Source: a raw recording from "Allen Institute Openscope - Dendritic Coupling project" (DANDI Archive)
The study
Awake, head-fixed mice, free to run on a wheel, watched Gabor-patch sequences and natural movies, first habitual and, in later sessions, with patterns violated. The collection was made to ask whether coupling between apical dendrites and cell bodies of pyramidal neurons depends on how well visual input matches predictions.

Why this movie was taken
It is one recording of many, not chosen for what it shows, with movies played in their habitual forward direction. Female mouse 698808 (Rbp4-Cre;Camk2a-tTA;Ai93, 111 days old), anteromedial visual area. Layer 5 pyramidal neurons express GCaMP6f, brighter when calcium rises with activity. Two-photon, two planes at once: left, nominal depth 19 µm, aimed at apical dendrites; right, 337 µm, aimed at cell bodies. A bright cell may ghost at the same spot in the other panel. Clip 0 to 50.11 s, 160 frames, each averaging 3 raw frames (9.5 Hz), about 0.31 s apart, so brief events are blurred. Motion-corrected and denoised by the authors; fixed contrast set separately per panel, gamma 0.7; scale not recorded. Movies: 'flower' 0.8-9.8 and 10.8-19.8 s, 'worms' 20.8-29.8 s, 'Touch of Evil' 30.8-39.8 s, 'flower' 40.8-49.8 s, blank screen between. Recorded running speed is about zero throughout.

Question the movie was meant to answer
Which structures in each plane change brightness, when, and is there any relation to the movies or between planes?

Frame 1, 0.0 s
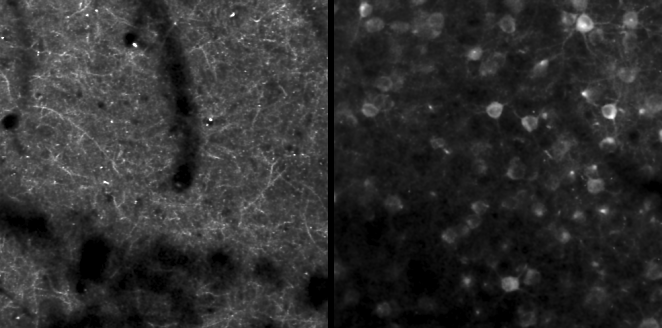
Layer 5 pyramidal neurons span the cortical depth. In mouse cortex generally, their cell bodies integrate local and feedforward input, while apical tufts in layer 1 collect long-range feedback. Back-propagating spikes and dendritic calcium spikes link the two compartments, and the study asks whether that coupling depends on how well a scene matches expectation. This clip supplies only the familiar case, movies in their habitual direction.

In the superficial plane, thin dendritic branches and bright puncta, probably spines, varicosities or processes crossing the focal plane, sit in a dense neuropil of unresolved processes. Blood vessels run through it as unlabelled gaps, since only the neurons make GCaMP6f. In the deeper plane, many somata appear as rings because the indicator is largely kept out of the nucleus; a few extend dendrites, and small compact spots are probably apical trunks or the caps of cells centred at another depth. Nothing here traces a given tuft to its soma.

The screen is still blank and the mouse is stationary, so this is a pre-stimulus reference. Somata differ widely in brightness, but one frame cannot separate high calcium from high expression or better focus. Activity will have to be read from changes within each structure.

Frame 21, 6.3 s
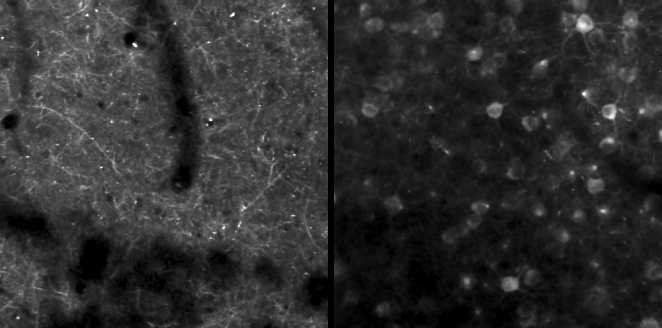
With the flower movie on from 0.8 s, the layer 5 neurons respond sparsely and one at a time, not as a population. Several somata that were bright under the blank screen fade over the first seconds, so part of their opening brightness was probably calcium from earlier firing being cleared. A soma at the lower right edge of the deeper plane flares at 1.6 s, 0.8 s after movie onset, fitting a short spike burst reported by GCaMP6f. A compact, soma-like structure low in the plane flares at 4.1 s and has mostly decayed by 5.4 s.

In the superficial plane the main event is one long, curved dendrite, which fills with calcium along its whole visible length at 4.4–4.7 s and is nearly back to rest at 5.0 s. No soma flares with it, so its cell is probably outside the deeper plane. The continuous filling suggests a regenerative dendritic event or back-propagating spikes; other branches of the same tuft may lie outside this thin section. At 6.0–6.3 s puncta along and near an oblique branch light separately, which fits more local calcium entry. A simultaneous brightening at matching edge positions in both planes from 4.1 s could be a ghost, so it is not evidence of coupling. The later flower repeats will test whether any of this timing is stimulus-locked.

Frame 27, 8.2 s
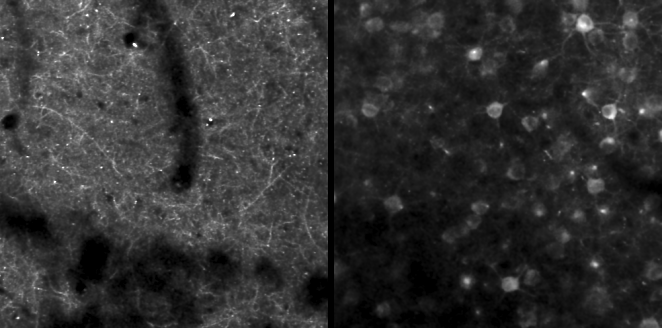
The layer 5 neurons keep firing singly rather than together as the flower movie runs on. One soma in the upper part of the deeper plane jumps in brightness between 6.6 and 6.9 s, stays high until about 7.6 s, then partly fades by 8.2 s. Its fine proximal dendrites stand out more clearly near the peak, so calcium probably rose there too, as expected when spikes invade the dendrites. The plateau probably reflects repeated spikes. The compact soma-like structure that flared at 4.1 s fires again, peaking at 7.6–7.9 s, and a small spot to one side of it appears around 7.6 s and is still bright at 8.2 s. This second spot may be a trunk or cell cap.

In layer 1, the puncta along the oblique branch have halved by 6.6 s and are mostly gone by 7.2 s, while the branch remains visible. Such a brief event fits local calcium entry. No comparable tuft event accompanies the somatic transients, and nothing links these dendrites to those somata.

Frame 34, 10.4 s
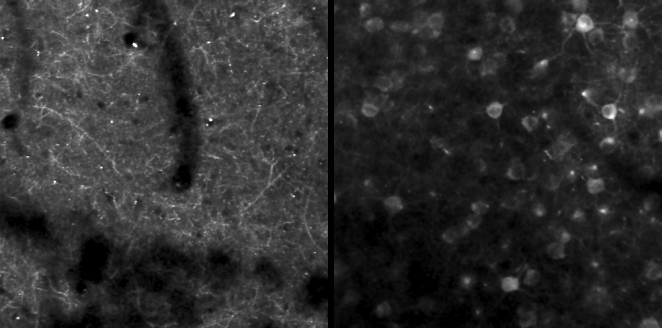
Several layer 1 dendrites now undergo strong, branch-restricted calcium events, the clearest so far, near the end of the flower movie. Two segments near the lower right edge light at 8.5 s and stay lit at 8.8 s, when a forked branch and two short segments on the left join them; all are near baseline by 9.5 s. Continuous filling along each branch suggests regenerative calcium entry or back-propagating spikes rather than isolated spine inputs.

A soma left of centre in the deeper plane also flares at 8.8 s with its proximal dendrites, then decays until about 10.4 s. Its onset matches that of the left tuft branches, and their different shapes argue against a ghost, so they could share a cell; one coincidence cannot establish that. The right-hand dendrites rose earlier, without an obvious somatic partner.

A second soma, lower right of centre, is bright by 9.5 s, peaks around 9.8 s and is fading by 10.4 s, without comparable branch-wide tuft activity.

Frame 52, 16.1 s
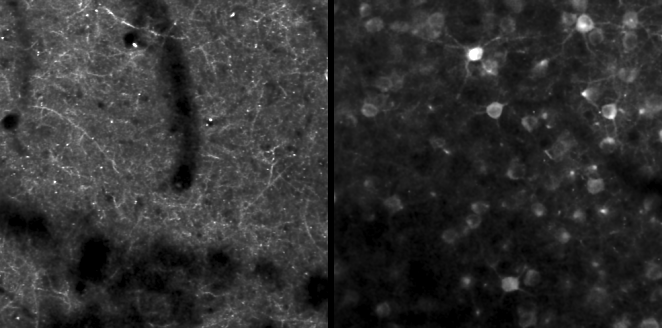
A layer 5 neuron in the upper part of the deeper plane fires strongly about 5 s into the second flower movie. Near baseline at 15.1 s, its soma jumps at 15.8 s and outshines all others by 16.1 s, and calcium reveals its radiating proximal dendrites, fitting a high-frequency spike burst. It is the same soma that jumped at 6.9 s, about 6 s into the first showing, so its firing is a candidate for a recurring response, though not at exactly the same moment. A faint neighbouring soma also brightens, perhaps only through overlapping dendrites or out-of-focus light.

At 15.8 s a long layer 1 dendrite lights near the vessel, almost above that soma, and puncta appear beside the oblique branch on the right. The dendrite's course differs from the soma and its deep dendrites, arguing against a ghost. A shared cell is plausible, but the dendrite stayed dark during the weaker 6.9 s flare.

The lower-edge soma that flared 0.8 s into the first showing flares again at 11.0 s, just after movie onset, while several short tuft branches brighten at 11.3–11.7 s. The long curved dendrite relights faintly at 14.5 s, at the same point of the movie as before. The low structure that flared at 4.1 s shows no flare at the equivalent time, 14.2 s. Repeats are therefore partial at best.

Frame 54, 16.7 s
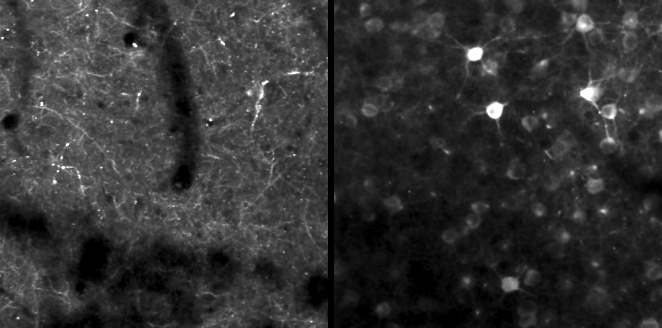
Two more layer 5 neurons now fire strongly, which fits spike bursts. The middle soma goes from baseline to very bright between 16.4 and 16.7 s; the right-hand cell, already rising at 16.4 s, clips by 16.7 s and shows several calcium-filled proximal dendrites. The soma that was brightest at 16.1 s dips slightly at 16.4 s and rebrightens, suggesting a second burst. Its neighbour brightens during that dip and then fades, so the neighbour probably has activity of its own, not just overlapping light as I allowed earlier.

In layer 1, the dendrite near the vessel fades by 16.4 s. A thick, angled branch then lights almost directly above the right-hand soma as that soma flares. A diffuse patch there could be a ghost, but the branch's own course argues for real dendritic calcium, plausibly in the same cell. That soma's weaker flare at 8.8 s had not lit the branch, so only a strong burst may reach it. A lower-left cluster begins at 16.1–16.4 s without an obvious somatic partner.

This moment is 5.9 s into the movie. The same upper soma jumped 6.1 s into the first showing but about 5.0 s into this one, while the middle and right-hand bursts have no equal in the first showing, so the volley as a whole does not repeat.

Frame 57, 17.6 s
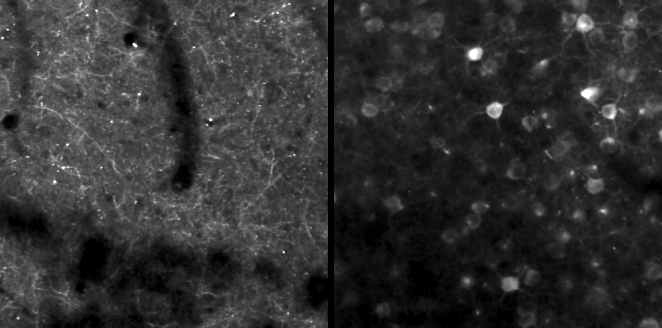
The layer 5 neurons are clearing calcium from the last volley, and no strong new event begins although the flower movie is still playing. The angled layer 1 branch stays lit at 17.0 s, then drops to about a third of its peak by 17.3 s. The lower-left cluster behaves differently: it falls only to about 60% by 17.6 s and remains visible, so it is probably being re-driven and does not follow the same event. The three active somata dim more gradually and remain bright at 17.6 s. Their proximal dendrites fade sooner, and the middle soma regains its indicator-poor nuclear outline.

Thin dendrites generally clear calcium faster because they have more membrane, and so more pumps, per volume. Slower somatic decay could also reflect continued spiking, and clipping at the brightest levels hides some of the early fall.

At 17.3 s the diffuse patch beside the angled branch persists while the branch itself has mostly gone. The patch therefore behaves like a ghost of the still-bright soma, whereas the branch has its own time course, strengthening the case for genuine dendritic calcium. Different decay rates do not rule out a shared cell, nor do they prove one.

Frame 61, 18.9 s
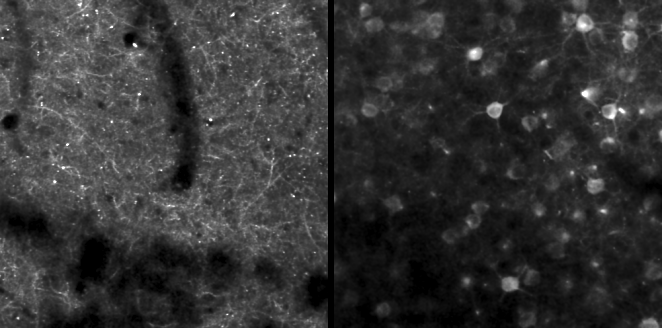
While three layer 5 somata go on clearing calcium from the earlier volley, several other structures become active. A soma near the upper right of the deeper plane brightens abruptly by 18.6 s and stays bright at 18.9 s, with its nucleus still dim, fitting a modest spike burst. The lower-edge soma and one at lower right also rise at 18.6 s. At 18.9 s a short, rod-shaped process beside the right-hand ring-shaped soma lights sharply while that soma barely changes. This is probably an obliquely cut dendrite or apical trunk of another cell, perhaps centred deeper, though one frame cannot separate back-propagating spikes from local dendritic calcium entry.

Layer 1 shows only weak changes in puncta and short segments over a slowly brightening neuropil, so the new somatic activity has no obvious tuft partner; those tufts may lie outside the imaged plane.

This moment corresponds to 8.6–8.9 s in the first flower movie, when several tuft branches and a left-of-centre soma fired strongly. Neither event recurs clearly here, which argues against reliable stimulus locking.

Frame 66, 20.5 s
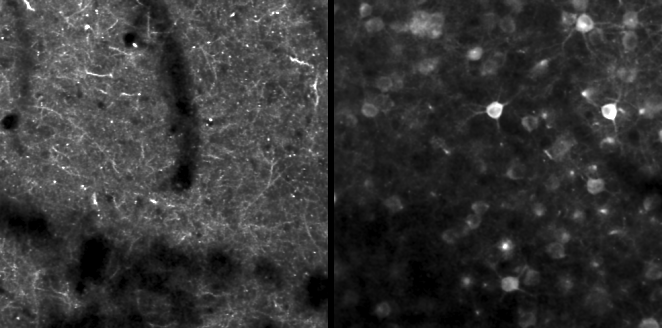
As the flower movie gives way to the blank screen at 19.8 s, the right-hand ring-shaped soma fires strongly for the first time. It jumps to clipping by 19.9 s and lights its proximal dendrites, fitting a spike burst, then starts to dim by 20.5 s. It is the neighbour of the right-hand cell that burst at 16.7 s, which is still clearing calcium. Frame averaging leaves its onset too close to movie offset to call it an off response. The rod-like process beside it peaks earlier, at 19.2 s, supporting a separate cell. The middle soma rebrightens at 20.2–20.5 s.

During the blank, a small spot low in the deeper plane, probably an apical trunk, flares at 20.2 s and peaks at 20.5 s. Layer 1 branches near the right edge and at the lower left rise with it in the same two frames, with another at the upper left, so trunk and widely spread tuft branches could belong to one cell, filled by back-propagating spikes or a dendritic calcium spike. Other branches left of the vessel begin to light at 20.5 s as the middle soma rises. These events occur without a movie, so ongoing activity or a delayed offset response could drive them.

The ring-shaped soma lights only a faint ghost-like patch in layer 1; any tuft it has is outside the plane or was not recruited.

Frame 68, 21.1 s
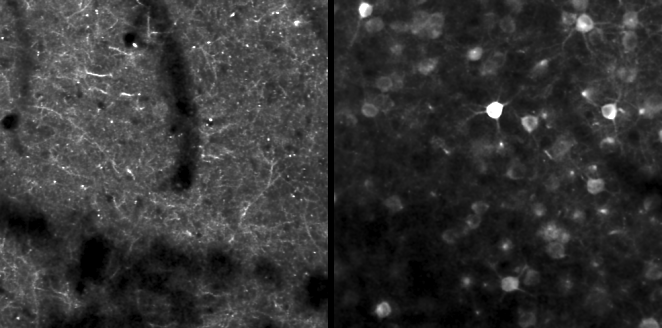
Several layer 5 neurons become active together around the start of the worms movie at 20.8 s. A soma at upper left flares briefly at 20.8 s; by 21.1 s a soma in the upper-left corner flares abruptly with a thin process, the ring-shaped neighbour of the middle soma brightens, and a diffuse cluster lower down, faint at 20.8 s, strengthens. A soma near the lower-left edge also rises from 20.8 s. Their timing could fit a visual onset response, but worms plays only once here and chance firing remains possible. The middle soma began rising during the blank, so the movie did not start its burst; it clips at 20.8–21.1 s.

In layer 1, the right-edge, upper-left and lower-left branches have dropped sharply by 20.8 s, as the low deep spot that flared with them also falls, consistent with one cell. The segments left of the vessel instead peak then and partly fade by 21.1 s, roughly following the middle soma's rise. Their branching and offset position rule against a ghost, so shared origin is possible, but none of the newly active somata has a clear new tuft partner.

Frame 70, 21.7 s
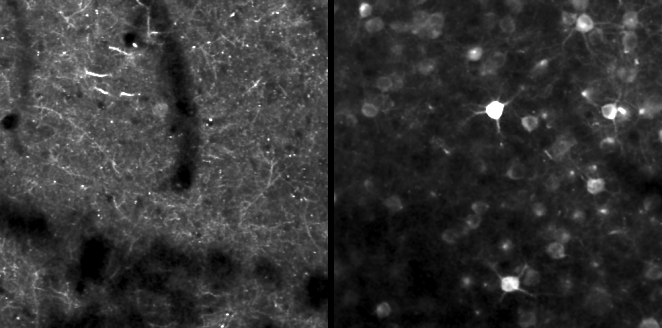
The middle layer 5 neuron fires a second burst about a second into the worms movie, and the layer 1 branches left of the vessel follow it. Its soma dims at 21.4 s, then clips again at 21.7 s as calcium fills its proximal dendrites. The branches are weak at 21.4 s, then several segments light together by 21.7 s. A faint round patch directly above the soma is probably its ghost, whereas the branches lie elsewhere with their own shapes. This repeated dip and rebound is the best evidence yet for a shared cell, with bursts and tuft calcium rising together, although frame averaging hides which came first.

The rod-like process beside the right-hand soma relights at 21.4 s without that soma flaring, again supporting a separate cell. A low soma fires by 21.7 s, lighting its dendrites. The upper-left and lower-left somata and the diffuse cluster fade, so any response to movie onset was brief.

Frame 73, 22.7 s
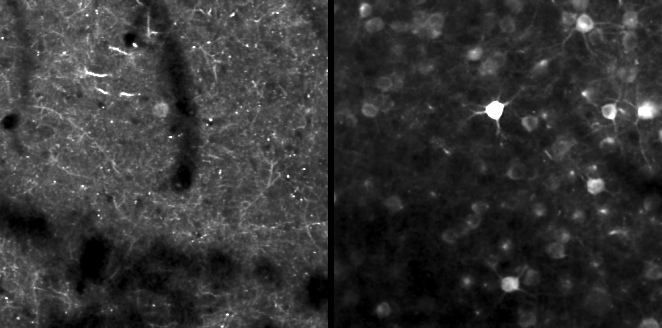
A layer 5 neuron near the right edge of the deeper plane fires strongly while the middle neuron stays active. Beside a compact spot that was already lit, its soma rises at 22.4 s and is very bright by 22.7 s, when calcium reveals a long descending dendrite. This stepwise rise suggests a burst or building spike train; the spot may be its trunk or another cell's process. It has no clear tuft partner in layer 1.

The middle soma stays clipped, hiding its peaks, but its unclipped ghost in layer 1 looks brightest at 22.7 s, as its proximal dendrites strengthen. The branches left of the vessel weaken by 22.4 s and recover at 22.7 s, so renewed spiking probably accompanies their rebound, modestly supporting a shared cell.

The rod-like process and the low soma fade. A curved process, lower right of centre, lights at 22.4 s without an obvious soma. Nothing suggests a population-wide response to worms.

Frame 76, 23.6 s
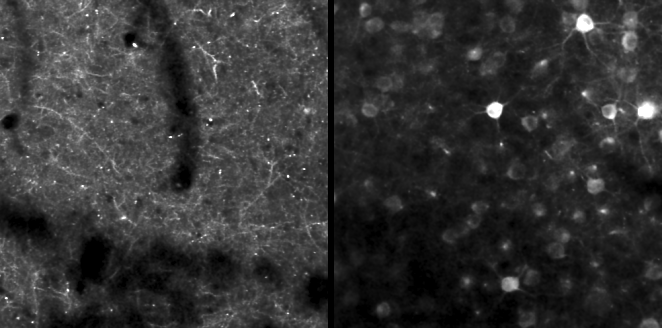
A layer 5 neuron near the upper right of the deeper plane fires strongly about 2.5 s into the worms movie, with layer 1 branches lighting at the same time. Its soma, already moderately bright at 23.0 s, clips at 23.3 s as calcium fills its proximal dendrites, then begins to dim. Over the same step, a forked dendrite right of the vessel and short segments nearby light and persist at 23.6 s. They surround the spot above that soma but have their own shapes, so they are not its ghost.

The right-edge soma rebounds in the same frame: it dims at 23.0 s while its compact neighbouring spot stays bright, then rises at 23.3 s and again by 23.6 s. The forked dendrite had also brightened faintly at 22.4–22.7 s and dipped at 23.0 s, as the right-edge soma did. Either soma could therefore own it, and this interval cannot decide.

The middle neuron now winds down: its ghost and the branches left of the vessel fall together by 23.0 s and are much lower by 23.3 s, while its soma stays clipped until about 23.6 s. That modestly extends their shared time course. A soma below the upper-right neuron also brightens modestly.

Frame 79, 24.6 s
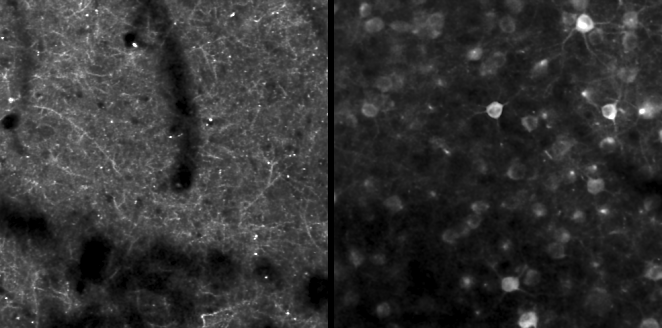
A layer 5 neuron at the lower edge of the deeper plane fires as the previous volley clears. Its soma flares by 24.3 s and stays bright at 24.6 s; over the same step, a bent, continuously lit layer 1 branch appears close above it and persists. The branch's shape argues against a ghost, so back-propagating spikes or a dendritic calcium spike in the same cell are plausible, but this is one coincidence.

The right-hand ring-shaped soma brightens more gradually by 24.3–24.6 s, with its proximal dendrites but no clear layer 1 partner. Separate layer 1 puncta also light, without obvious partners.

The forked dendrite right of the vessel is nearly gone by 24.0 s, while the upper-right soma fades slowly, again fitting faster dendritic clearance. The middle soma regains its nuclear outline as a spot along its descending process fades, so that spot is probably its own dendrite. The right-edge soma dims while its compact neighbour stays bright, confirming their different calcium dynamics.

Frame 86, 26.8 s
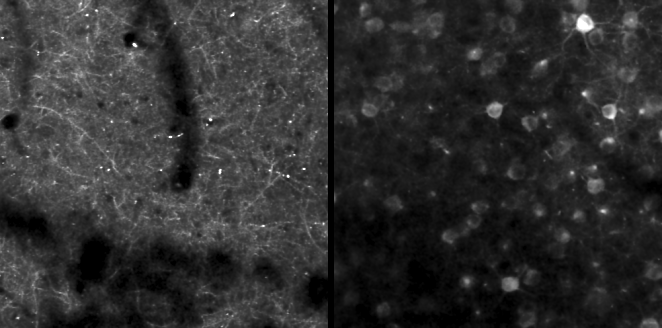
The upper-right layer 5 neuron fires again 4–5 s into the worms movie while most of the earlier volley clears. Its soma rises from 25.5 s to separate peaks at 25.8 and 26.5 s, with proximal dendrites visible, fitting two rounds of renewed spiking weaker than the burst at 23.3 s. The forked layer 1 dendrite that lit at 23.3 s does not return, so tuft calcium does not follow every burst of this cell, or the dendrite belongs to another, such as the right-edge neuron, which is now quiet.

Layer 1 instead shows scattered puncta, some in rows, beside the vessel, near the oblique branch and toward the right edge. A few begin by 25.5 s; many are lit together by 25.8–26.5 s and are still visible at 26.8 s. Such beaded, widespread co-activation could come from axonal boutons of one labelled cell rather than a dendrite, though spines or crossing dendrites remain possible.

The bent branch is gone by 24.9 s, while its candidate soma at the lower edge fades over 24.9–25.2 s. A compact low structure flares at 25.8 s and mostly fades by 26.5 s, without a clear tuft partner.

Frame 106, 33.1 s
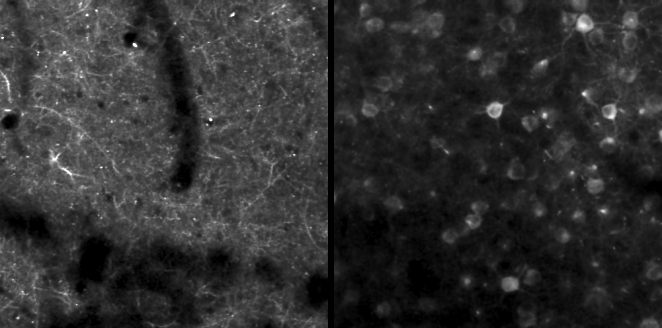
Layer 1 dendrites light in three separate, brief branch-restricted events as worms gives way to blank and then Touch of Evil, while most layer 5 somata stay quiet. One branch near the upper left lights at 29.6–29.9 s and has nearly gone by 30.2 s. A long lower-left branch lights at 30.2 s, during the blank, and peaks at 30.6 s; a lower-edge branch follows and peaks at 30.9 s, and both have subsided by 31.5 s. A branch point and segments by the left-hand vessel light at 33.1 s. The lower-left event began before the movie, so Touch of Evil did not trigger it; single presentations leave the others open.

At 30.6–30.9 s thin oblique processes also light in the deeper plane, without an obvious soma, and a compact trunk-like spot flares. The oblique processes could belong to the same cell as the lower branches, with its soma out of plane. A soma beside the upper-right neuron fires modestly at 28.4 and 29.9 s, and members of a lower pair at 28.4 and 30.2 s. The middle soma begins to rise at 33.1 s while the branches left of the central vessel stay dark.

The upper-right soma clears slowly, while the scattered puncta fade together to about a quarter by 27.7 s, compatible with one axon.

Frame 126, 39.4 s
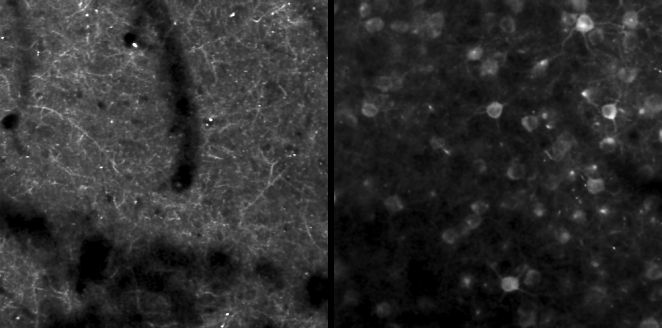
Layer 5 activity stays sparse through most of Touch of Evil, with brief events in single neurons. The middle soma bursts at 33.4 s, reaching nearly the displayed level of its 16.7 s event, and has decayed by 35.3 s. Its candidate branches left of the central vessel stay dark. Its ghost in layer 1, which does not clip, rises much less than during the 20.8–22.7 s bursts that lit those branches, so a weaker burst may simply fail to fill the tuft, or the pairing is wrong. A compact spot beside it and one of a lower pair also flare at 33.4 s. The branch point and segments lit at 33.1 s are gone by 33.7 s.

By 36.9 s a soma above the middle cell flares with its dendrites, and both members of the lower pair brighten; all have largely faded by 38.4 s. Rows of layer 1 puncta light at 36.9–37.5 s, far from the flaring soma and perhaps along a single axon.

At 38.1–38.4 s a compact deep process, probably an apical trunk, flares as an oblique layer 1 branch right of the vessel and separate segments above it and across the vessel light together. All have faded by 39.4 s. They are too extended for a ghost, so trunk and tuft could belong to one cell. The same process flared more weakly at 30.9 s without these branches. A single showing cannot establish stimulus locking.

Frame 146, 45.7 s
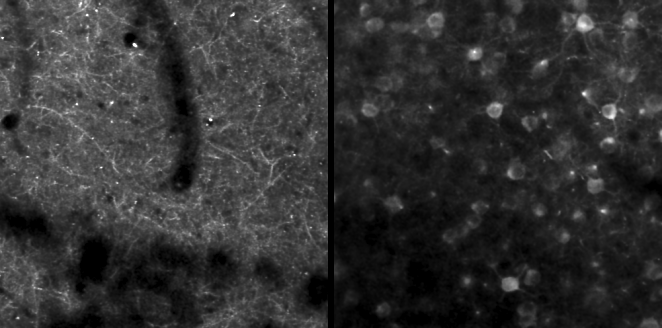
Layer 5 neurons again fire in sparse, staggered single-cell events as the flower movie returns at 40.8 s. The middle soma bursts at 39.7–40.0 s, as Touch of Evil ends, and has nearly recovered by 40.6 s. Its candidate branches left of the central vessel stay dark; its unclipped ghost is again small, as expected if this burst was weaker than those around 21 s.

By 41.6 s a lower-left edge soma and one at lower right brighten, and a short row of layer 1 puncta lights. A low soma bursts at 42.2 s, lighting its dendrites, without a clear tuft partner, and a top-edge soma follows at 44.7 s.

At 42.9 s a bar-like process beside a pale soma right of centre lights while that soma barely changes, so it is probably an apical trunk of another cell. It is not the rod beside the ring-shaped soma, which stays flat. In the same frame short layer 1 segments light faintly on both sides of the vessel, possibly its tuft; they fade within a second, before the bar does.

By 45.7 s two upper somata and one right of centre brighten modestly. One is the upper soma that fired about 6 and 5 s into the earlier flower showings, and it now rises about 5 s into this one. Three rough repeats make it the best candidate for a stimulus response, though this flare is the weakest.

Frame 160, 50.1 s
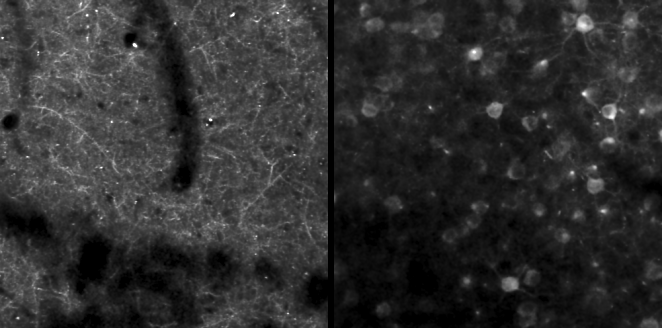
Layer 5 activity stays sparse and staggered to the end of the flower movie, but at 46.0 s one event spans both depths. The bar-like process right of centre flares sharply while several layer 1 segments light on both sides of the vessel; all have subsided by 46.9 s. Their spread and branching exceed a ghost. The same segments near the vessel lit faintly with the bar's weaker flare at 42.9 s, so this is a graded repeat: a larger trunk signal with larger tuft signals, as expected if both belong to one cell filled by back-propagating spikes or a dendritic calcium spike.

A soma at lower right fires strongly at 47.3–47.6 s, lighting a dendrite, and dims by 48.5 s. Short layer 1 segments and puncta light at 47.6 s only, a possible but single coincidence. At 48.2 s a compact deep process flares as several upper-left tuft branches light in the same frame, another possible trunk–tuft pair. The lower-edge soma that fired at 24.3 s brightens more weakly at 48.5 s, and its candidate bent branch stays dark.

The upper soma that flared at 46.0 s fires again from 49.8 s into the blank, so it does not need the movie to fire. Across the clip, no response proved reliably stimulus-locked; some tuft–soma or tuft–trunk pairings repeated, but only when the deep signal was large.

